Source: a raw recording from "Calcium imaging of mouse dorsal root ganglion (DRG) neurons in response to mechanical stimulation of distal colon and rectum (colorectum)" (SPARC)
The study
The authors record sensory neurons in ganglia still connected to the distal colon and rectum (colorectum), to characterise their responses to mechanical and chemical stimuli and map where responding neurons lie in thoracolumbar and lumbosacral DRG. Only a small share of a ganglion's neurons serve the colon.

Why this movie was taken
It is one of many recordings, not chosen for what it shows. It films the T12 ganglion of a male mouse, 18.7 weeks, zymosan group, ex vivo, by widefield imaging. VGLUT2 sensory neurons express the calcium sensor GCaMP6f (brighter when calcium rises). The stimulus, inferred from the file name, is probably graded distension (15 to 60 mmHg); onset times are not recorded. Top: fluorescence, reduced in size. Bottom: same field, aligned, showing each spot's rise over baseline relative to its surroundings (black none, white 4%), lightly smoothed in space and time. It hides field-wide changes; focus shifts, movement or debris can light it up, and rings or crescents during shifts are probably dust. The 175 frames are one in 12 of 2100, so brief events can be missed. No time stamps (complete recordings in the series last about 30 to 35 s); scale not recorded.

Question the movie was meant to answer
Do any neurons in this ganglion change their calcium signal during the recording, and if so which, when and how?

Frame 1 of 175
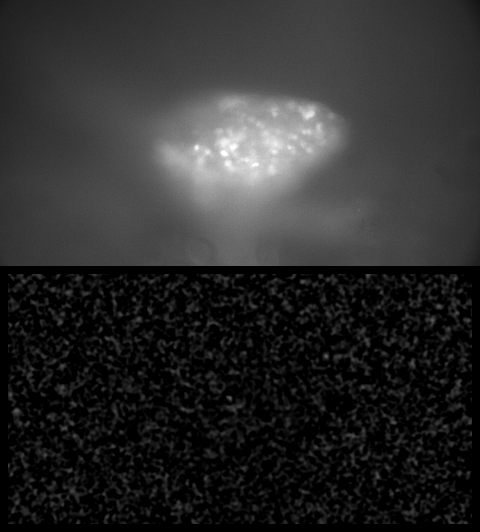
The T12 ganglion holds the cell bodies of sensory neurons whose axons run one way to peripheral tissue and the other way to the spinal cord; here a small share should still reach the colorectum. When the gut wall stretches, mechanically gated channels in colonic endings depolarise them, and spikes travel toward the cord, also invading the soma. There, voltage-gated calcium channels open and GCaMP6f brightens, usually rising within a fraction of a second and fading over a second or so in other preparations. The probable stimulus, graded distension, would test which neurons respond and at what pressure; in other work, zymosan inflammation can sensitise such afferents, but one recording cannot show that.

At the start the ganglion appears quiet. Dozens of VGLUT2 neurons stand out as round somata packed in the ganglion, above a haze from deeper cells and axons, which continues into the paler trunks leaving it. Some somata are much brighter than their neighbours, which probably reflects more sensor, higher resting calcium or better focus, not firing. The rise map shows grain of similar strength inside and outside the ganglion; two slightly brighter specks, one within the ganglion and one near its edge, barely exceed it and cannot be called responses.

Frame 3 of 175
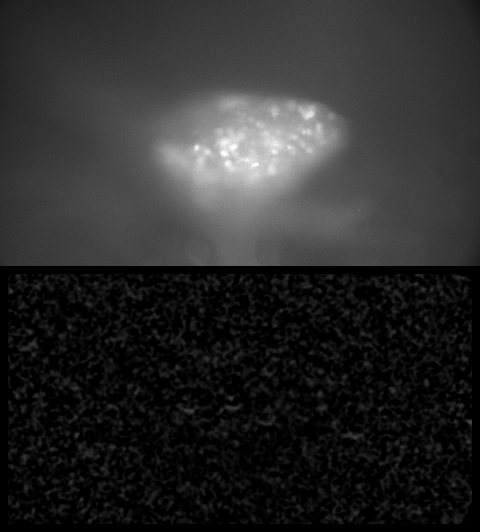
The ganglion's VGLUT2 neurons still appear to be at rest, with no convincing calcium rise in any soma. The same cells keep their relative brightness, as expected if the bright ones simply hold more sensor or sit in better focus, since a soma firing a burst would brighten against its neighbours.

A few faint, thin arcs now show in the rise map, two in the middle and toward the left end of the ganglion, and a similar one just outside it. They are segments of rings about twice as wide as a soma, all face the same way and do not trace the outlines of individual cells, whereas calcium entering a soma should fill a round, cell-sized patch. They are most likely dust on the optics, against which the ganglion lies slightly off its reference position. Of the two earlier specks, the one inside the ganglion persists only weakly and the other has faded into the grain, so neither has developed into a response. Either distension has not begun, or it is not yet recruiting visible neurons here; the frames so far cannot tell these apart.

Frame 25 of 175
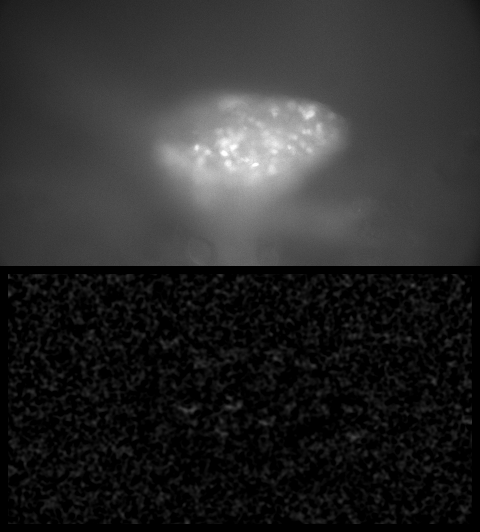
The VGLUT2 neurons remain at rest: over this stretch, roughly four seconds if this is a complete recording, no soma shows a round, cell-sized calcium rise, and the bright cells keep their rank against their neighbours.

The thin arcs in the middle and toward the left end of the ganglion stay in place at nearly constant strength, with similar ones just outside the ganglion. A brief burst should have brightened the soma and decayed within a second or two, as GCaMP6f does in mouse DRG somata (PMC6513768). Sustained firing could hold calcium up longer, but it should fill the cell body rather than light one edge of a ring wider than a cell. Their steadiness fits dust seen against a ganglion that is holding still, so nothing here suggests that the tissue has yet been moved.

If distension has begun, it has not visibly recruited these neurons. Colonic afferents could still be firing with single spikes too sparse to lift somatic calcium above the grain, or in cells out of focus.

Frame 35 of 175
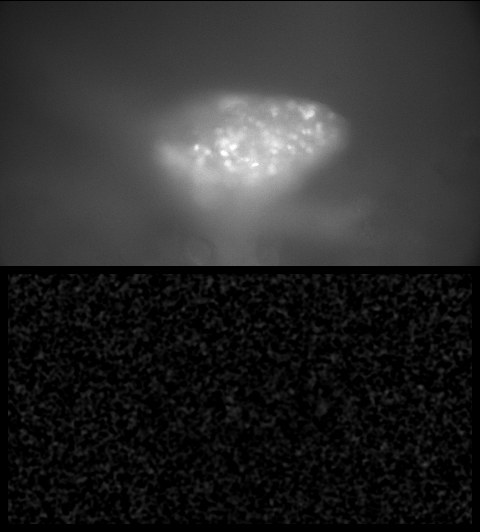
The VGLUT2 neurons still show no convincing calcium response, but the ganglion now begins to move. Near the end of these roughly two seconds a thin blank strip opens at the upper border of the registered field, which means the tissue has left the position it held since the start. The dust arcs in the middle and toward the left end of the ganglion fade together into the grain at the same moment, as expected when the tissue slides under marks fixed on the optics. Separate neurons could stop firing together if a shared stimulus ended, but their calcium would have filled the somata before decaying.

A pull passed along the attached nerves, for instance as the gut begins to distend, could shift the ganglion like this, but that is a guess at this point.

A faint, broader patch now lies among the somata toward the right end of the ganglion. It barely exceeds the grain and has only just appeared, so it would need to strengthen or persist to suggest calcium entry. So far, no neuron can be identified as recruited by distension.

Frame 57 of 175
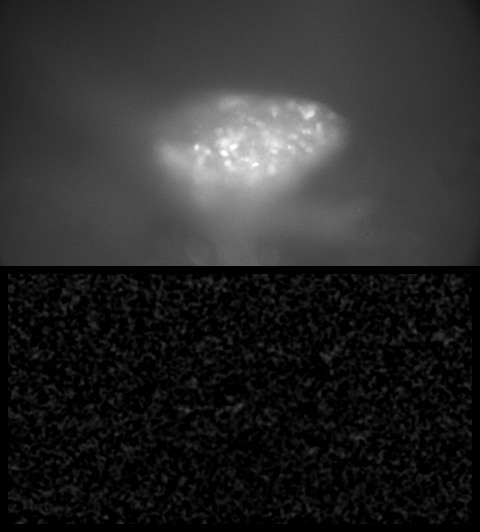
The VGLUT2 neurons stay at rest through roughly four more seconds, with no soma brightening against its neighbours, although the ganglion spends nearly all of them displaced. The small shift that had just begun is held steadily, then released near the end, when the border strip closes and the dust arcs return in the middle and toward the left end of the ganglion, on the same side as at the start. The whole excursion lasts some four seconds with a definite start and stop.

That is close to the 5-second pressure steps used in this type of preparation (PMC6513768), so the first, weakest distension step probably tugged on the ganglion through its nerves. Movement alone cannot prove it. If so, that step recruited no visible neuron here, since a responding soma should have shown a rise and decay, or an elevation lasting as long as the pull.

The faint patch among the somata toward the right end has not strengthened and cannot be told from the grain. Any colonic afferents here remain silent, too weakly active to detect, or out of focus.

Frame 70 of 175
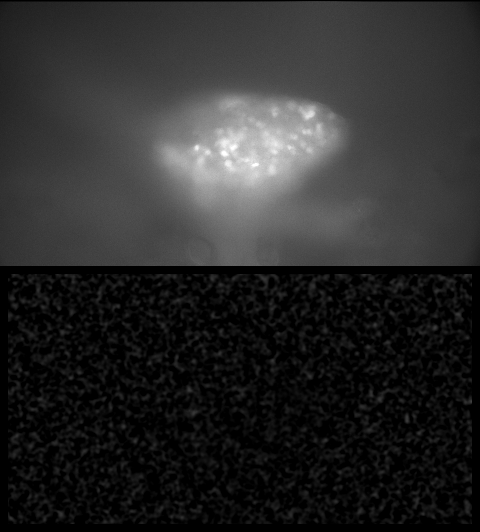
The VGLUT2 neurons remain at rest over these two to three seconds, with no soma filling with a calcium rise or brightening against its neighbours. The ganglion stays at its resting position for most of the stretch, where the dust arcs in the middle and toward the left end stand out. It then moves off again over the last half second or so, as the arcs fade together and a blank strip reopens at the upper border. The rest lasted about two seconds. A second pull following the first after a pause fits stepped distension better than random drift, though the stimulus itself is not recorded.

By the end, the rise map inside the ganglion looks no different from outside it. About 40% of the recording has passed without a detectable response. If the first displacement was a pressure step, the colonic afferents in view were below threshold or fired too sparsely to detect.

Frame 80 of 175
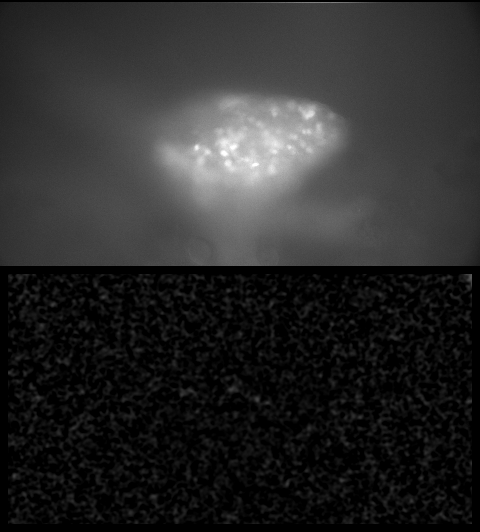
The VGLUT2 neurons show no clear calcium response for most of these roughly two seconds, while the ganglion is pulled further than before. The strip at the upper border doubles in width and stays so. The short patches that emerge in the middle of the ganglion and toward its left end are the upper edges of the dust rings whose lower edges showed at rest, and they keep to one edge without growing into a round cell body. This second displacement already exceeds the first, as rising pressure steps would produce, although that link remains a guess.

At the very end, a small compact speck appears among the somata in the middle of the ganglion, to the right of those patches. It lies away from the ring edges and was absent a fraction of a second earlier. It is still too weak to call calcium entry in a single neuron, and would have to strengthen in place to be convincing.

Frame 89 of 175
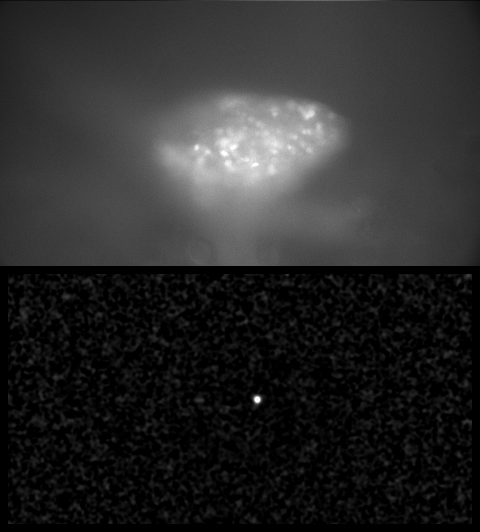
One VGLUT2 neuron in the middle of the ganglion now shows the first convincing calcium response. The compact speck seen at the last moment brightens in place, half-way up within about half a second and levelling off after about a second and a half, at some 6 to 7% above its surroundings. It fills a round spot without the one-sided edge of the dust marks, and its neighbours stay at baseline, so tissue movement is an unlikely cause.

Repeated spikes probably keep opening calcium channels in the soma, since a single burst would rise faster and soon begin to decay. The cell is slightly dimmer than its surroundings at rest, so resting brightness did not predict responsiveness.

The rise began about two seconds after the ganglion started its second displacement, which is released only at the end of this stretch. If that displacement marks a pressure step, the neuron did not fire briskly at its onset. A high threshold reached late, a gut contraction during the step, or spontaneous firing would all fit, and its target organ is unproven.

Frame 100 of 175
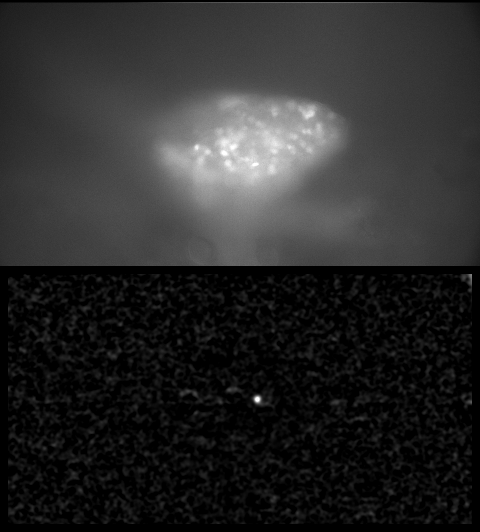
The responding neuron in the middle of the ganglion holds its calcium up for roughly two more seconds, still filling a compact round spot. GCaMP6f in mouse DRG somata usually returns to baseline within one to two seconds (PMC6513768), so repeated spiking, keeping calcium entry ahead of its removal, is now the better explanation. The signal eases from about 6.5% to about 5% above its surroundings and then levels, which suggests somewhat slower firing that does not stop.

No second neuron joins. The ganglion itself goes back to rest for most of this stretch, with dust arcs on the lower side of their rings, and is then displaced again, further than before, as the arcs flip to the upper side. The neuron's calcium stays high through both the release and the new pull. If these displacements follow pressure in the gut, its firing did not stop when pressure fell, so a slowly adapting stretch afferent is a poorer fit than after-discharge, a local gut contraction or spontaneous firing.

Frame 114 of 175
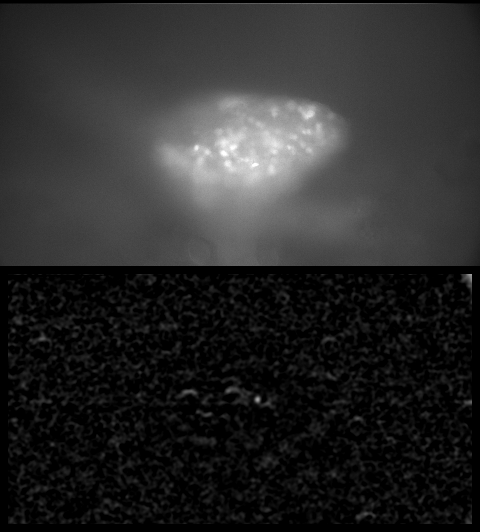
The active neuron in the middle of the ganglion is now losing its calcium signal. It stays level for roughly the first half of this stretch of two to three seconds, then falls by about half over the last second or so, still clearly above baseline. Its firing has probably slowed or stopped, letting pumps and intracellular stores remove calcium faster than spikes admit it. The whole response has lasted some six to seven seconds, longer than one brief burst would explain.

The ganglion stays displaced throughout, further than in either earlier pull, as the widened border strip and stronger dust arcs inside and outside the ganglion show. The neuron therefore quietens while the presumed distension is still held. That argues against falling pressure as the cause; adaptation of the ending or the end of a spontaneous bout would fit better. No second neuron is recruited. The spot fades in place while the displacement hardly changes, so the dimming is not a movement effect.

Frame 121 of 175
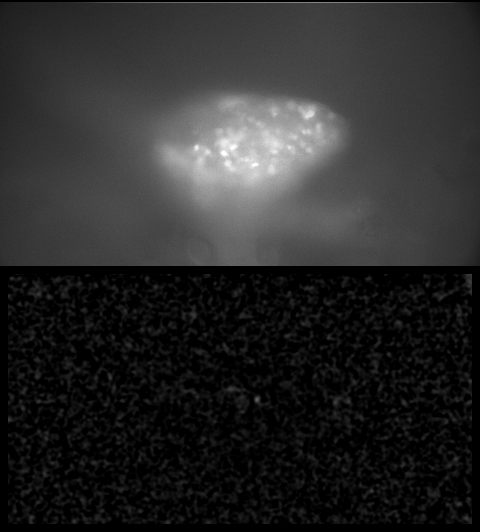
The active neuron in the middle of the ganglion stops clearing calcium smoothly. Its spot dims for the first half-second, to about 1.5% above its surroundings, and then holds there as a faint, compact remnant in the same place. GCaMP6f after an abrupt stop should have kept falling, so a few residual spikes are probably still admitting calcium; slow release from stores would look similar.

The ganglion is still displaced for most of this stretch, then lets go at the end, when the dust arcs inside and outside it drop almost together within about a fifth of a second. The remnant is unchanged by that release, so it is residual calcium and not displacement.

A weak, diffuse patch near the right end of the ganglion flickers and begins to fade with the release. It lies on the ganglion's margin and accompanied this displacement before, so it is probably the tissue border shifting, and no second responder can be named.

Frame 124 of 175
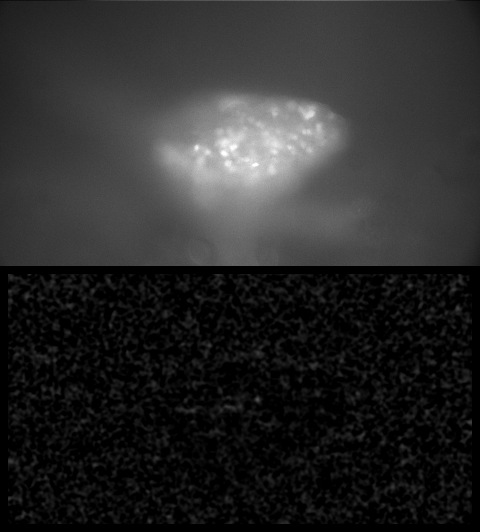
The active neuron in the middle of the ganglion is in the last part of its recovery: over roughly half a second its compact spot fades only slightly and still stands above the grain. The low, nearly level signal suggests that occasional spikes are still balancing the pumps and stores that remove calcium, or that the last of the load is leaving slowly. There is no fresh rise, so the neuron shows no sign of a second bout of firing.

The ganglion completes its return to rest in the same half-second. The weak patch near its right end is lost in the grain at once, together with the displacement, which supports a moving tissue border there and not a second responder. The dust arcs to the left of the active cell pass from the upper to the lower side of their rings, as at earlier rests. The neuron's remnant stays compact and in place through this return, supporting residual calcium as its source.

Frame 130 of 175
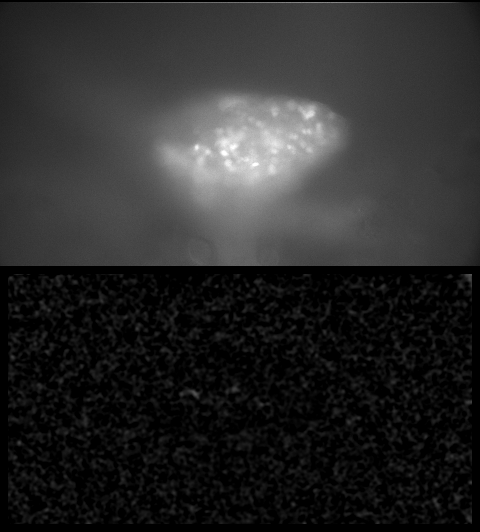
The active neuron in the middle of the ganglion has now returned to its calcium baseline, as far as the grain allows. Its faint remnant fades into the grain about half-way through this roughly one-second stretch and does not come back, so calcium removal has caught up with entry, and any remaining spikes are too sparse to detect. From first rise to loss, the response spans some eight to nine seconds, with a decline over about the last three to four that paused at a low level. That shape suits a prolonged firing bout that tapered off better than one that stopped abruptly.

No other VGLUT2 neuron takes over. The ganglion rests for most of this stretch, then starts to move again at the very end: the lower dust arcs fade, upper ones begin to show and the border strip reopens. It comes after a pause of a little over a second, as in a repeating series of pulls, and no calcium rise fills a cell body.

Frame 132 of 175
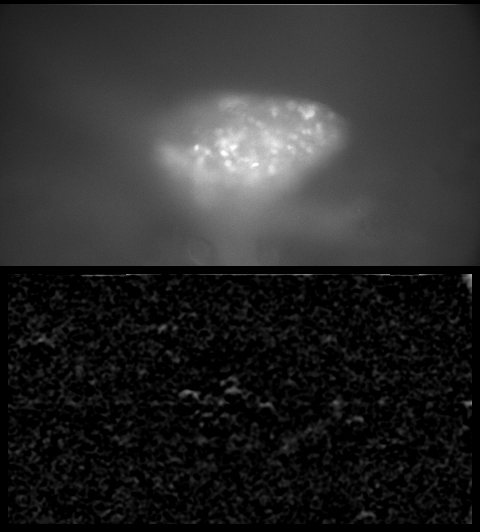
The VGLUT2 neurons stay at their calcium baseline over this interval of less than half a second, while the ganglion is pulled abruptly further than at any time before. The border strip widens in step, and the dust arcs strengthen on the upper side of their rings, joined by others in the middle, toward the right end and outside the ganglion, where there are no somata. A faint band also follows the ganglion's lower right margin. None of these fills a cell body, and firing would not light up cell-free ground and the tissue border within the same fraction of a second.

The neuron that responded earlier shows no compact round spot yet. This is the fourth and largest displacement, which fits the strongest of four distension steps pulling on the attached nerves. That link is inferred from the movement, not recorded, and a weak calcium rise could be hidden among the arcs.

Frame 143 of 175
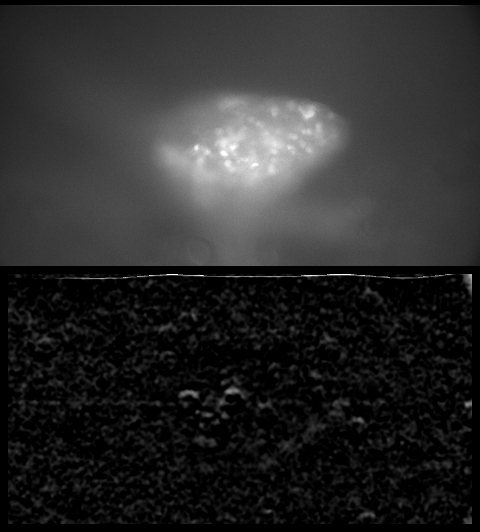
The VGLUT2 neurons show no convincing new calcium response over roughly two seconds. At the site of the neuron that fired earlier, a faint knob appears within about half a second of the largest pull, lasts about a second and is gone again by the end. It could be a few spikes, but it is less than a fifth of the earlier response and runs into the edge of a dust ring, so it cannot be counted. It does fade while the displacement holds and even grows slightly, which displacement alone does not readily explain.

The ganglion holds its displaced position: the dust arcs in the middle and toward the left end persist and thicken, the band along the lower right margin stays, and the marks outside remain. This steady hold fits a maintained pull on the attached nerves. If it marks the highest distension pressure, the strongest stretch has not clearly re-engaged the earlier responder or recruited a neighbour. A weak rise could still be masked beneath the arcs.

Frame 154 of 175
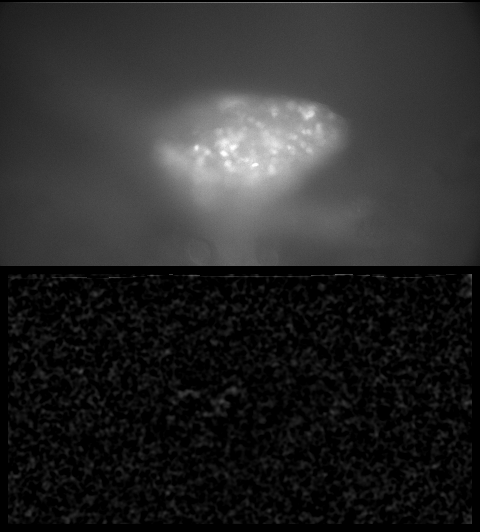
The VGLUT2 neurons stay at their calcium baseline for roughly two more seconds, and the neuron that fired earlier shows no second clear bout. The ganglion holds its displaced position for most of this time, then the dust arcs, the lower right margin band and the marks outside all collapse together within less than half a second as the blank upper strip closes. GCaMP6f in neurons that had stopped firing should fade over a second or two, and differently from cell to cell, so this abrupt loss supports displacement over calcium clearance.

This pull lasted four to five seconds with quick onset and release, much like the earlier, smaller ones. That regularity fits a pressure step ending and letting the nerves go slack better than drift or irregular gut contraction. With the arcs reduced to faint traces, no filled soma is uncovered beneath them, so sustained firing hidden there is unlikely; a brief weak rise could still have been missed.

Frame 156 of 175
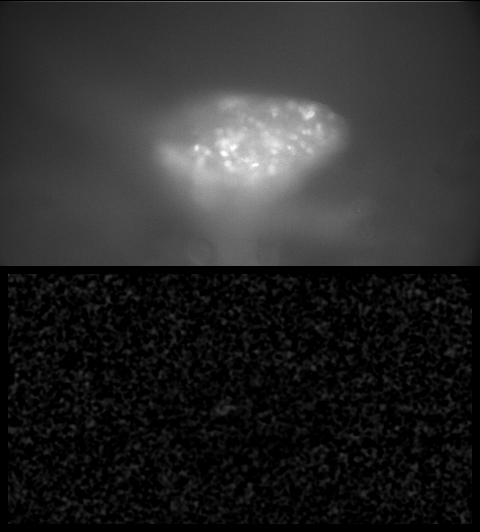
The VGLUT2 neurons stay at their calcium baseline over this interval of less than half a second, while the ganglion finishes returning to rest. The last upper dust arcs toward the left end disappear by the middle of the interval, and the glow along the upper edge of the field goes with them, which again ties those arcs to displacement and not to calcium leaving several cells.

One faint, ragged patch shows among the bright somata just left of the middle of the ganglion. Faint marks lit the same place during the earlier rests, where the lower edge of a dust ring crosses it, so it is probably the mark of the tissue being back in position. Slight calcium entry in one of those cells cannot be excluded, and would have to grow into a filled soma to count. The neuron that fired earlier shows no second bout, so one response remains the only convincing one.

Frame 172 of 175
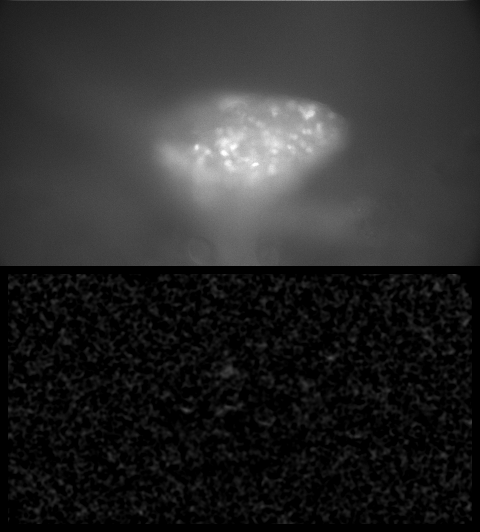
A weak second calcium signal may now be starting. Over the blurred group of cell bodies near the upper margin of the ganglion, left of the middle, a faint patch emerges soon after the ganglion returns to rest, builds over one to two seconds to about 1% above its surroundings, then weakens slightly but is still there at the end. It is about twice as wide as the confirmed responder, as expected if light from a neuron below the focal plane is spread and diluted.

Movement explains it poorly: the tissue was at this same resting position several times before without the patch, and the sharpness of the other somata does not change. Weak firing in a deeper neuron, beginning after the largest pull was released, is therefore plausible, but without a round outline or a recovery it stays a candidate.

The flat streak over bright somata below it is different. It lies along the lower edge of a dust ring and shows whenever the ganglion rests. The neuron that fired earlier shows no second bout, so it is still the only convincing responder.

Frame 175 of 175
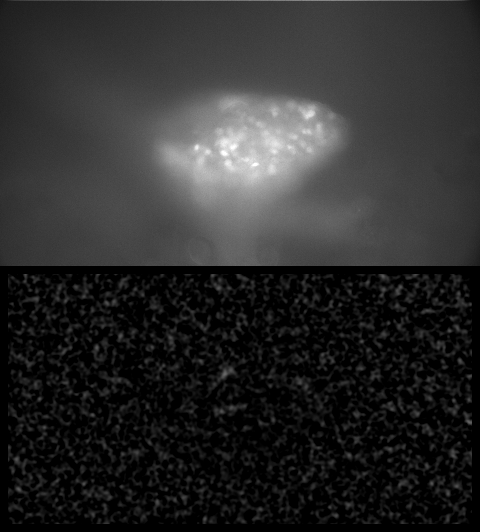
The VGLUT2 neurons end the recording close to their calcium baseline, with no new soma filling with calcium over this last half second or so. The weak patch near the upper margin of the ganglion, left of the middle, persists and may be slightly brighter. It looks like a slanting streak and does not round into a cell body, so weak, continuing firing in a blurred, deeper neuron is plausible but unconfirmed, and its recovery is not filmed. The flat streak over bright somata below it is the lower edge of a dust ring, seen whenever the ganglion rests. The grain strengthens across the whole field in the last frame, probably because smoothing has fewer frames to average there, so it is not widespread activity.

One neuron in the middle of the ganglion therefore remains the only convincing responder, with a single sustained rise about midway and a slow recovery. That suits a prolonged firing bout. Its timing did not follow the ganglion's four displacements, which probably mark the distension steps, so neither its trigger nor its target organ can be established.

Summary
The T12 ganglion holds sensory somata linking peripheral tissue to the spinal cord. Stretch of the gut wall can make colonic endings fire; spikes that invade the soma admit calcium, which brightens GCaMP6f. Assuming a complete 30–35 s recording, the visible VGLUT2 neurons stayed quiet for about the first 13–16 s. One neuron in the middle of the ganglion then began to rise around frames 79–80, levelled off by frame 88 at 6–7% above its surroundings, and stayed above half its peak for about five seconds. Its calcium fell from about frame 108, paused at a low level near frames 117–125, and reached the grain near frame 127 (about 22–25 s). This suggests prolonged firing that tapered off. The ganglion was meanwhile displaced four times, each further than before (frames 34–55, 68–88, 98–121 and 129–153), for some four to five seconds each. These pulls probably mark the four distension steps. The arcs that come and go with them are rings of dust on the optics, not cells; the same rings appear at the same place in a recording from another mouse.

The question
Yes: one neuron changed its calcium signal convincingly. It rose once, midway through, held a sustained elevation, and recovered slowly, the whole response lasting some eight to nine seconds. Frames 89, 100 and 114 show it as a compact round spot, absent at frame 70 and gone by frame 130. A patch near the upper margin (from about frame 159 to the end, about 1%) is a weak candidate for a blurred, deeper neuron. A patch near the right end followed the displacement and is not a response.

The movie answers the question partly. The responder and its approximate timing are clear, but deep, brief or weak responses could be missed. Its firing did not follow the presumed pressure steps: it began about two seconds into the second, outlasted its release, faded during the third, and gave no clear response to the fourth and largest. In a shear recording of the same field this cell stayed silent while two others responded. Neither its trigger nor its target organ can be established.

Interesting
1. The neuron recovered over three to four seconds with a low shoulder, slower than the one to two seconds usual for GCaMP6f in these somata (PMC6513768). Firing may have tapered, or calcium clearance may be slow. Confidence is moderate. Full-rate traces, compared with decay after a defined nerve-evoked train, would separate these.

2. The displacements come at even intervals and grow, as 15 to 60 mmHg steps pulling on the nerves would. Another distension recording (T13) shows a similar growing series of four. Confidence is moderate: the shear recording of this ganglion also has pulses at this spacing, without the steady growth. If they are pressure steps, the responder is not a simple stretch encoder; after-discharge, gut contraction or spontaneous firing are alternatives. Simultaneous pressure recording, repeated distension, nerve traction alone and blocking contraction would test this.

3. The responder did not stand out at rest, while the brightest somata stayed silent. Resting brightness may therefore reflect sensor level, focus or resting calcium and not responsiveness. Confidence is low with one cell. Pooling recordings, adding a calcium-independent reference fluorophore and retrograde labelling from the colon would test it.

